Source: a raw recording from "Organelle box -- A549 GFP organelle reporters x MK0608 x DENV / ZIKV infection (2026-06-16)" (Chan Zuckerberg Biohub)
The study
Live human lung adenocarcinoma A549 cells, each well carrying one GFP organelle marker and one mCherry virus reporter, are filmed with or without dengue or Zika virus, and with the viral replication inhibitor MK-0608 or its solvent DMSO.

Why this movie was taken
It is one of 16 fields of well C4 (Zika virus plus DMSO vehicle). Other wells with this marker are uninfected with DMSO (A4), uninfected with MK-0608 (B4) and Zika with MK-0608 (D4). Top left: GFP-SEC61B, endoplasmic reticulum. Top right: label-free phase, one plane. Bottom left: mCherry pAL17, a ZIKV translocation sensor; from general knowledge, not the record, such sensors are anchored in the endoplasmic reticulum and move into the nucleus once cut by the viral protease. Bottom right: merge, GFP green, mCherry magenta. Spinning-disk confocal, 0.353 µm per pixel. Four frames, at 0, 6, 12 and 18 h after the first; filming began a few hours after virus was added (exact delay and dose not given). GFP is a maximum projection that may not span the whole cell depth. Display gamma is 0.7 and bright parts can saturate; bleaching, drift and focus are uncorrected. Cells can move, divide or detach unseen between frames. Fields of one well may overlap and are not independent replicates.

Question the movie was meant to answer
In a Zika-exposed, vehicle-treated well, do the distribution of the sensor, the endoplasmic reticulum marker and the cells' appearance change over 18 h, and if so when and in which cells?

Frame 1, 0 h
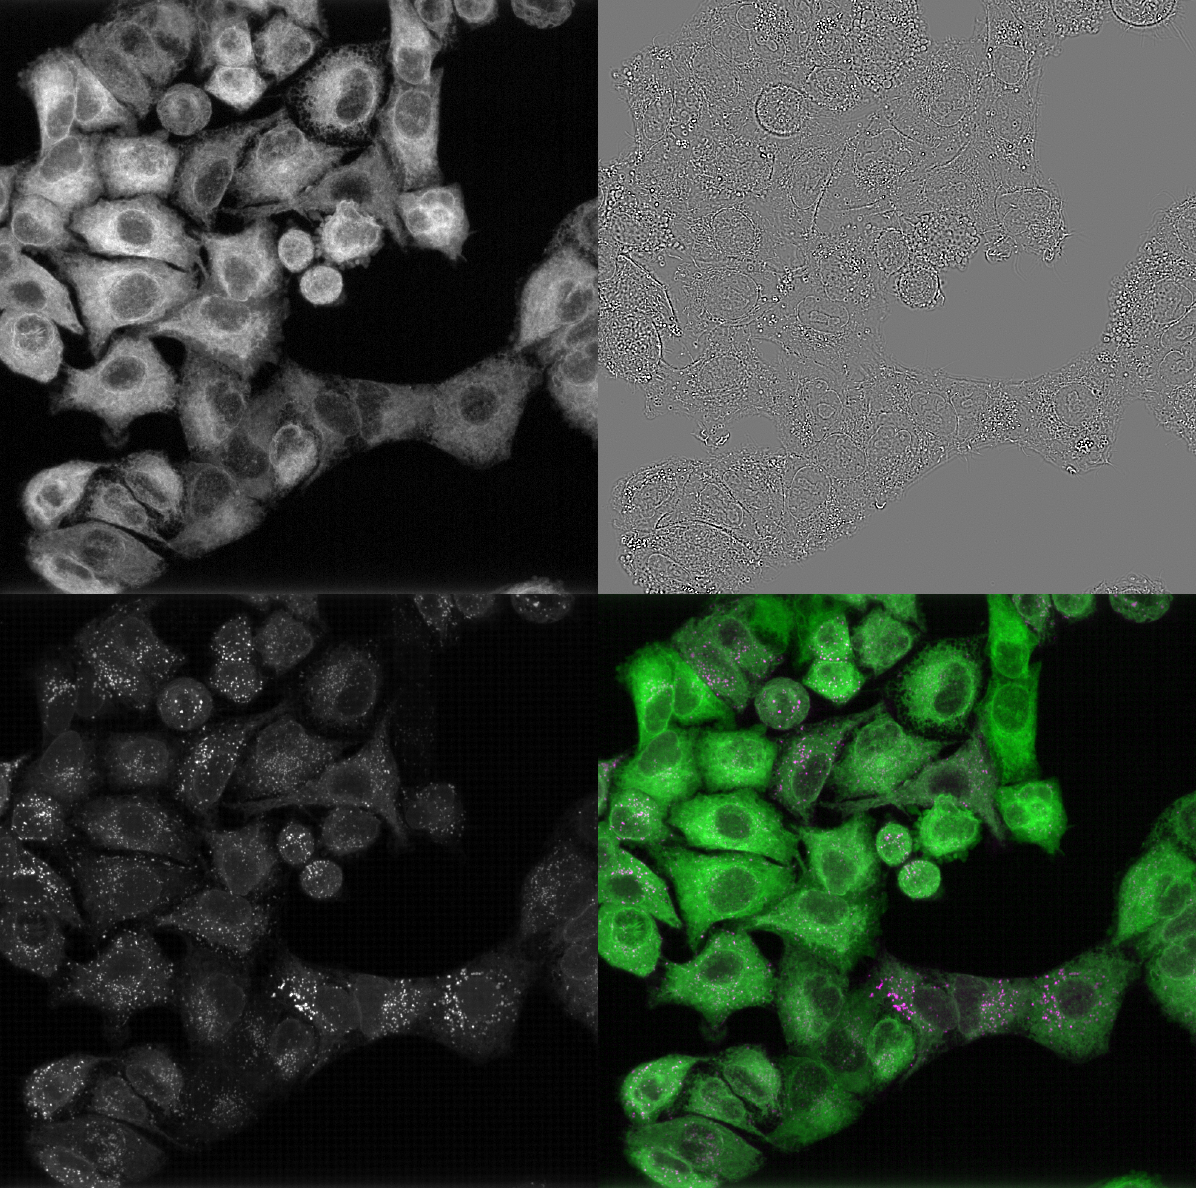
A549 lung epithelial cells grow here in adherent islands with open substrate between them, and their endoplasmic reticulum is where Zika virus would build its replication machinery. SEC61B, a subunit of the protein-import channel, marks this membrane as it spreads from the nuclear envelope through the cytoplasm. In flavivirus infections generally, the viral polyprotein is made and cut at the ER, and replication compartments form by remodelling its membrane. The sensor exploits this: while tethered it should stay at the ER, and once the viral protease cuts it, mCherry should enter the nucleus. With only DMSO present, replication is not pharmacologically blocked.

At this point the cells show no clear sign of protease activity. Most nuclei are darker than the surrounding cytoplasm in the sensor channel, as in uninfected wells, with a faint cytoplasmic signal and bright puncta. The puncta are equally common without virus and SEC61B is not matched to them, so they are probably mCherry held in lysosomes or aggregates. Sensor level varies greatly between cells, so brightness alone cannot identify infection. The ER is mostly spread out with a distinct nuclear rim; one large cell has a coarser, broken-up periphery, which some uninfected cells share. A few rounded cells, including a small adjacent pair, could be dividing, recently divided or loosely attached. Beside that pair, a cell at the island edge is already blebbing, so blebbing here precedes any visible protease signal; infection cannot be assigned to any of them.

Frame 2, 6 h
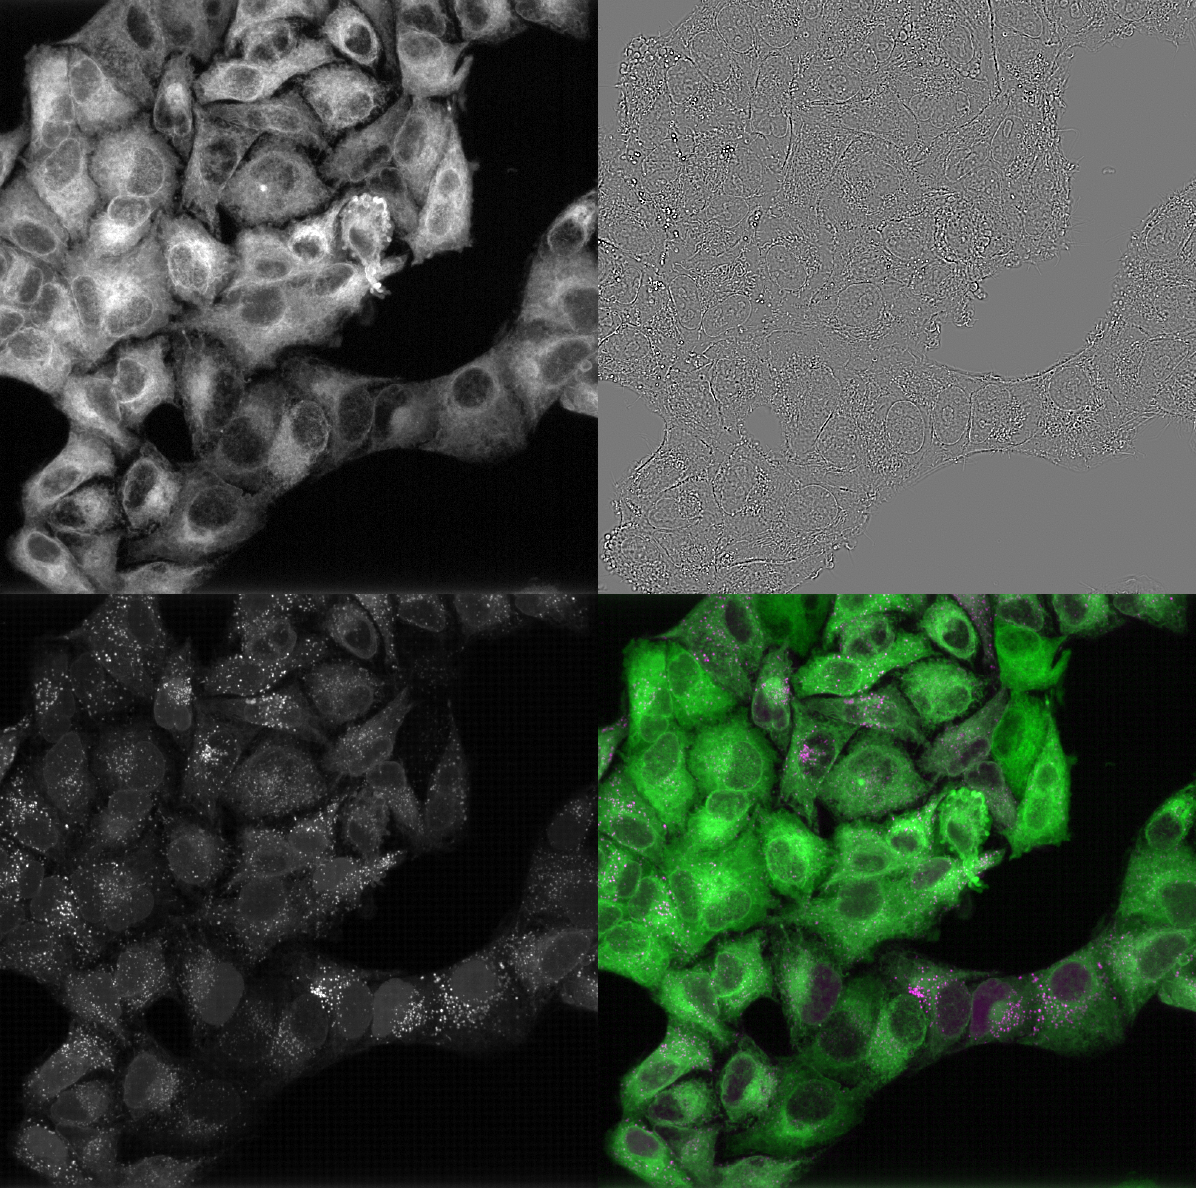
Viral protease is probably just becoming active in a few cells. The clearest are in the chain of cells bridging the two islands, where mCherry now fills two nuclei evenly at about 1.6 times their apparent 0 h level; a cell to their left has roughly doubled from a lower start. Cleavage at the ER would free the mCherry fragment for nuclear import, so these cells may already be making viral polyprotein. Elsewhere the evidence is weaker: a few nuclei in the main island look sensor-filled, but their levels overlap those of the brightest uninfected nuclei, and over the whole field bright nuclear signal does not yet exceed that in uninfected wells. About half of the nuclei are still dimmer than their surroundings, as expected if infection is patchy or unsynchronised. The bright puncta persist and do not track with nuclear signal.

In one bridge cell, SEC61B has gathered into a compact mass against an indented, sensor-filled nucleus; a cell to its left also has lopsided ER beside a sensor-filled nucleus. Zika is known to gather ER into dense matrices near the nucleus at its replication sites (PMC7708840), but SEC61B alone cannot show replication here. The sheet has closed many gaps, so cells are still spreading and moving. One blebbing cell at the island edge, near the one that was blebbing at 0 h and perhaps the same cell, lacks a clear sensor-filled nucleus, so its state cannot be assigned to infection.

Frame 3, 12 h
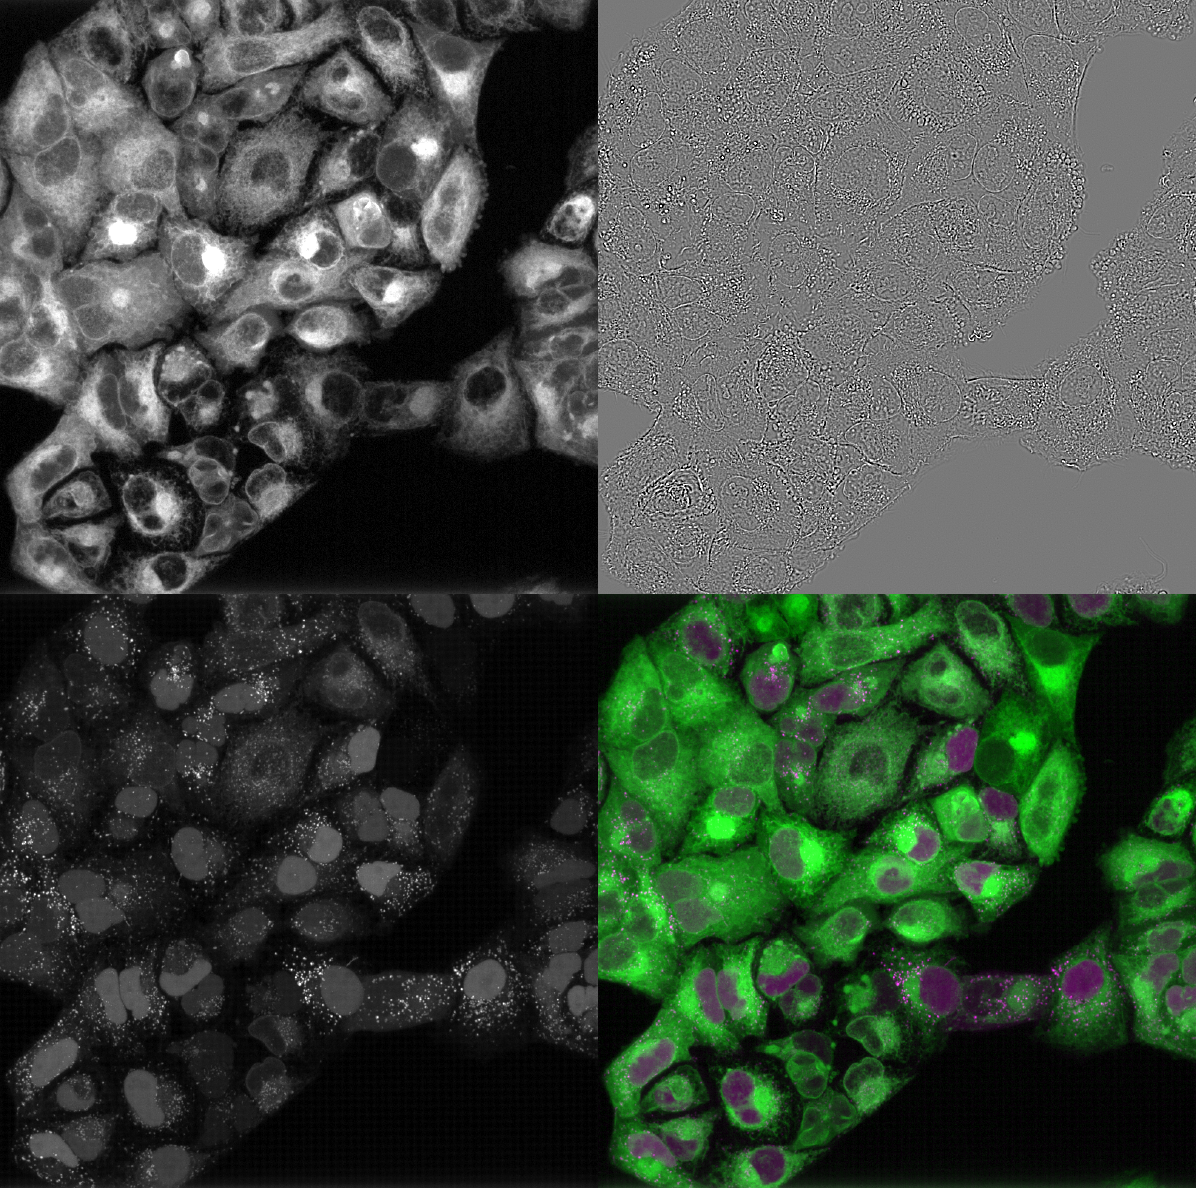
Viral protease activity has probably spread from a few cells to much of the field. Sensor mCherry now fills many nuclei across the main island as well as the bridge, typically at two to four times the surrounding cytoplasm, well above what uninfected nuclei reach. In many of these cells, SEC61B has changed from a spread network to a dense mass pressed against an indented nucleus, which links the two readouts more strongly than at 6 h. Zika is known to draw ER into dense perinuclear replication sites (PMC7708840), which could push the nucleus aside; that is the likely cause, though SEC61B does not show viral RNA.

The match is imperfect. Two edge cells with almost no sensor also have concentrated ER, so low sensor expression may hide infection. The large central cell keeps reticular ER and a dim nucleus, so it is uninfected or lagging.

One bridge cell, probably the 6 h cell with the compact ER, now has sensor spread evenly through the cell, with no nucleus standing out from the cytoplasm and no complete nuclear rim of SEC61B beside its ER mass. Its nuclear barrier has probably opened, as in mitosis or after envelope damage. Below the island, several low-sensor cells have shrunken ER drawn into smooth outlines or lumps. Beside the large central cell, a file of small cells with sensor-filled, lobed nuclei has also lost its reticular ER. Both suggest injury, whose cause is unproven.

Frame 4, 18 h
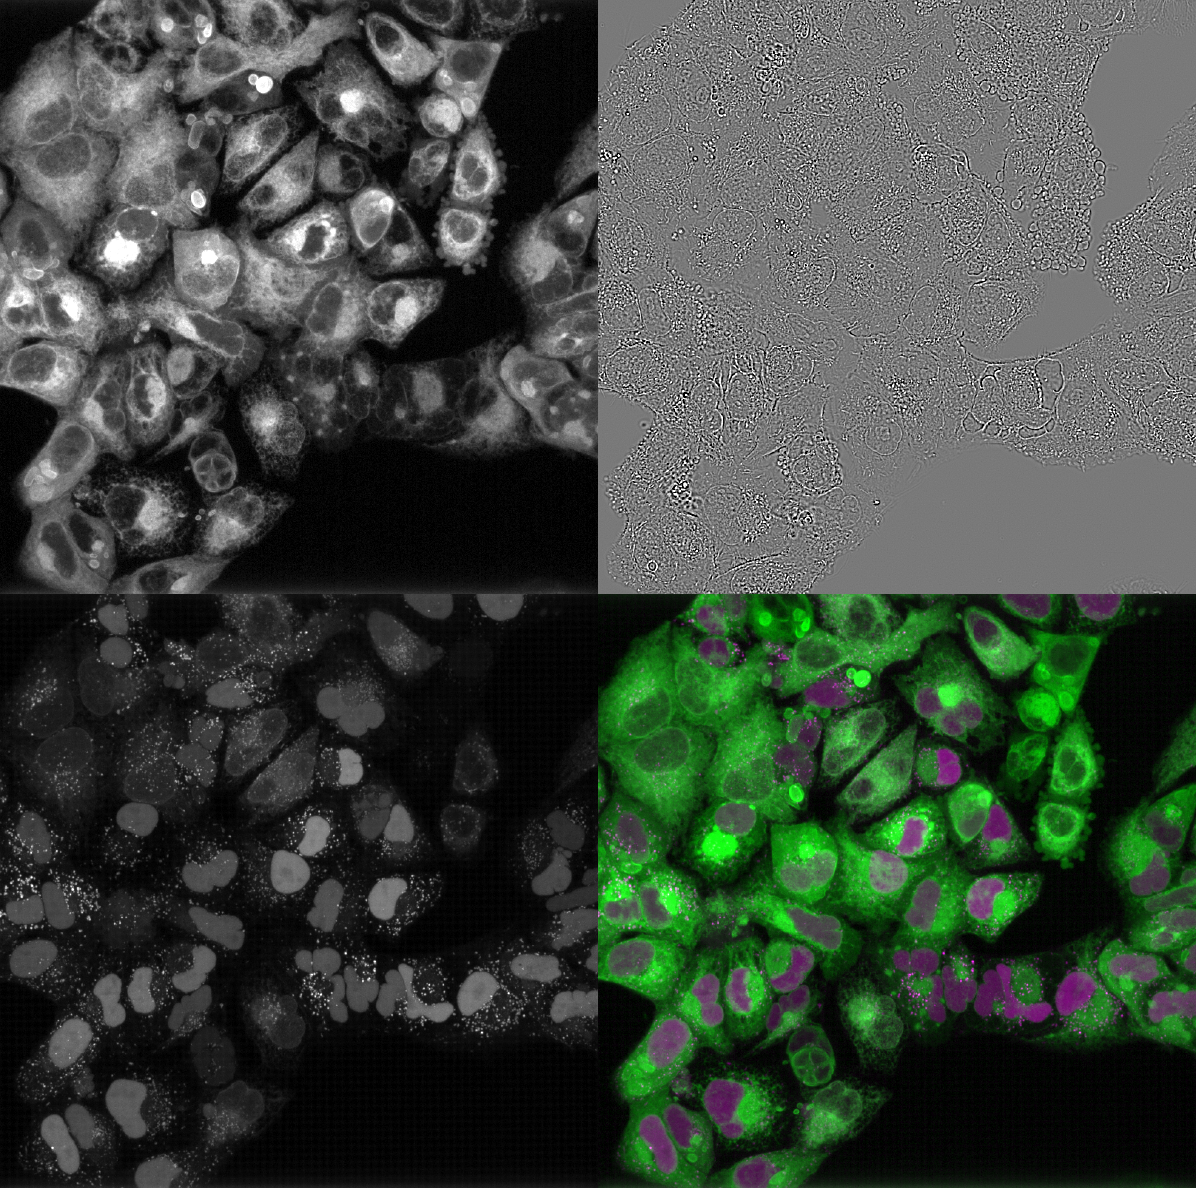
Infection is probably still spreading and deepening, while apparently uninfected or lagging cells may keep dividing. Nuclei already filled at 12 h have gained another 25 to 55% of sensor. A cell near the upper right of the island, with reticular ER and a dim nucleus at 12 h, has apparently converted: SEC61B forms a compact mass, ringed by sensor-filled nuclear lobes. By contrast, the large central cell is replaced by two smaller ones with spread ER and dim nuclei, probably its daughters. Two small blebbing cells stand at the outer edge where one elongated blebbing cell lay at 12 h; they may be its daughters, though that cell had two nuclear outlines at 6 h and may have been a pair. Upper-left cells still show no clear protease signal.

In the bridge, many sensor-filled nuclear bodies, outlined by SEC61B, now cluster around ER masses where sensor was diffuse at 12 h. Nuclear retention has therefore been regained, most simply by envelopes reforming after a mitosis that failed to divide the cell; cell fusion or deformation of existing nuclei remains possible. Lobed nuclei also occur in uninfected wells, so lobing alone is not a viral sign.

At the upper-right edge, low-sensor cells are rounded or vacuolated, and bright ER-derived bodies sit beside shrunken sensor-positive cells, suggesting injury. Uninfected wells show neither such strong nuclear sensor nor these dense ER masses. With MK-0608, both still appear, but nuclear filling is weaker and about one frame later. This supports virus as the cause of both, with replication amplifying them, though injury in any one cell is unexplained.

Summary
Zika virus makes and cuts its polyprotein at the endoplasmic reticulum (ER). The sensor should stay there until viral protease frees mCherry to enter the nucleus. At 0 h, most A549 cells had spread ER, nuclei darker than cytoplasm in the sensor channel, and sensor puncta that also occur without virus. By 6 h, mCherry had begun to fill nuclei in the bridge between islands and in a few other cells, and one bridge cell had ER packed against an indented nucleus. By 12 h, sensor-filled nuclei were common in the main island, many beside dense SEC61B masses. By 18 h, further cells had converted, filled nuclei were brighter, and many were bent or lobed. The likely chain is viral translation, sensor cleavage and ER gathering into a juxtanuclear replication zone that indents the nucleus, although viral RNA was not imaged. Response was uneven: upper-left cells kept spread ER without clear nuclear sensor, and a large central cell probably divided between 12 and 18 h. Some cells shrank, rounded or became vacuolated, for unproven reasons.

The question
Largely answered for the sensor and the ER. Nuclear sensor first rises at 6 h, mainly in the bridge, but over the field it does not yet exceed uninfected wells; strong nuclear signal covers none of the cell area at 0 and 6 h, about 3% at 12 h and 6% at 18 h, against at most 0.7% in two uninfected fields. ER compaction is isolated at 6 h and common at 12 and 18 h, usually but not always with nuclear sensor; the uninfected fields lack comparable dense masses. In two MK-0608 fields, strong nuclear sensor appears only at 18 h and covers 1–3%, with ER masses in some cells by 12 h, so the drug delays and weakens the response without abolishing it. This supports a viral cause amplified by replication. Appearance is less specific: blebbing is already present at 0 h and lobed nuclei occur in uninfected cells, while shrinkage, vacuolation and ER-derived bodies are clearest at 12–18 h. Six-hour gaps prevent exact onset times, ordering of sensor and ER changes within most cells, and secure tracking. Only one well per condition was compared.

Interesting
1. In the bridge, one cell had diffuse sensor and no complete nuclear rim at 12 h, and by 18 h many sensor-filled nuclear bodies cluster around ER masses there. Failed division fits best; fusion or deformation of a few nuclei is possible. Clustering is clear, but its cause is uncertain. Membrane and DNA dyes with imaging every 10 minutes would separate these.

2. Some cells with almost no sensor have concentrated ER at 12 h. Low sensor expression may hide infection, or stress may compact ER without it. The absence of such masses in uninfected fields favours hidden infection. I am fairly sure of the mismatch, not its cause. Staining for double-stranded RNA and NS3, in this well and controls, would tell.

3. Upper-left cells remain apparently unconverted at 18 h beside responding cells. They may have escaped entry, be lagging, be protected by interferon, or express too little sensor, though sensor puncta make the last less likely. Confidence in any one is low. Longer filming, viral RNA staining and interferon-pathway blockade with ruxolitinib would test this.

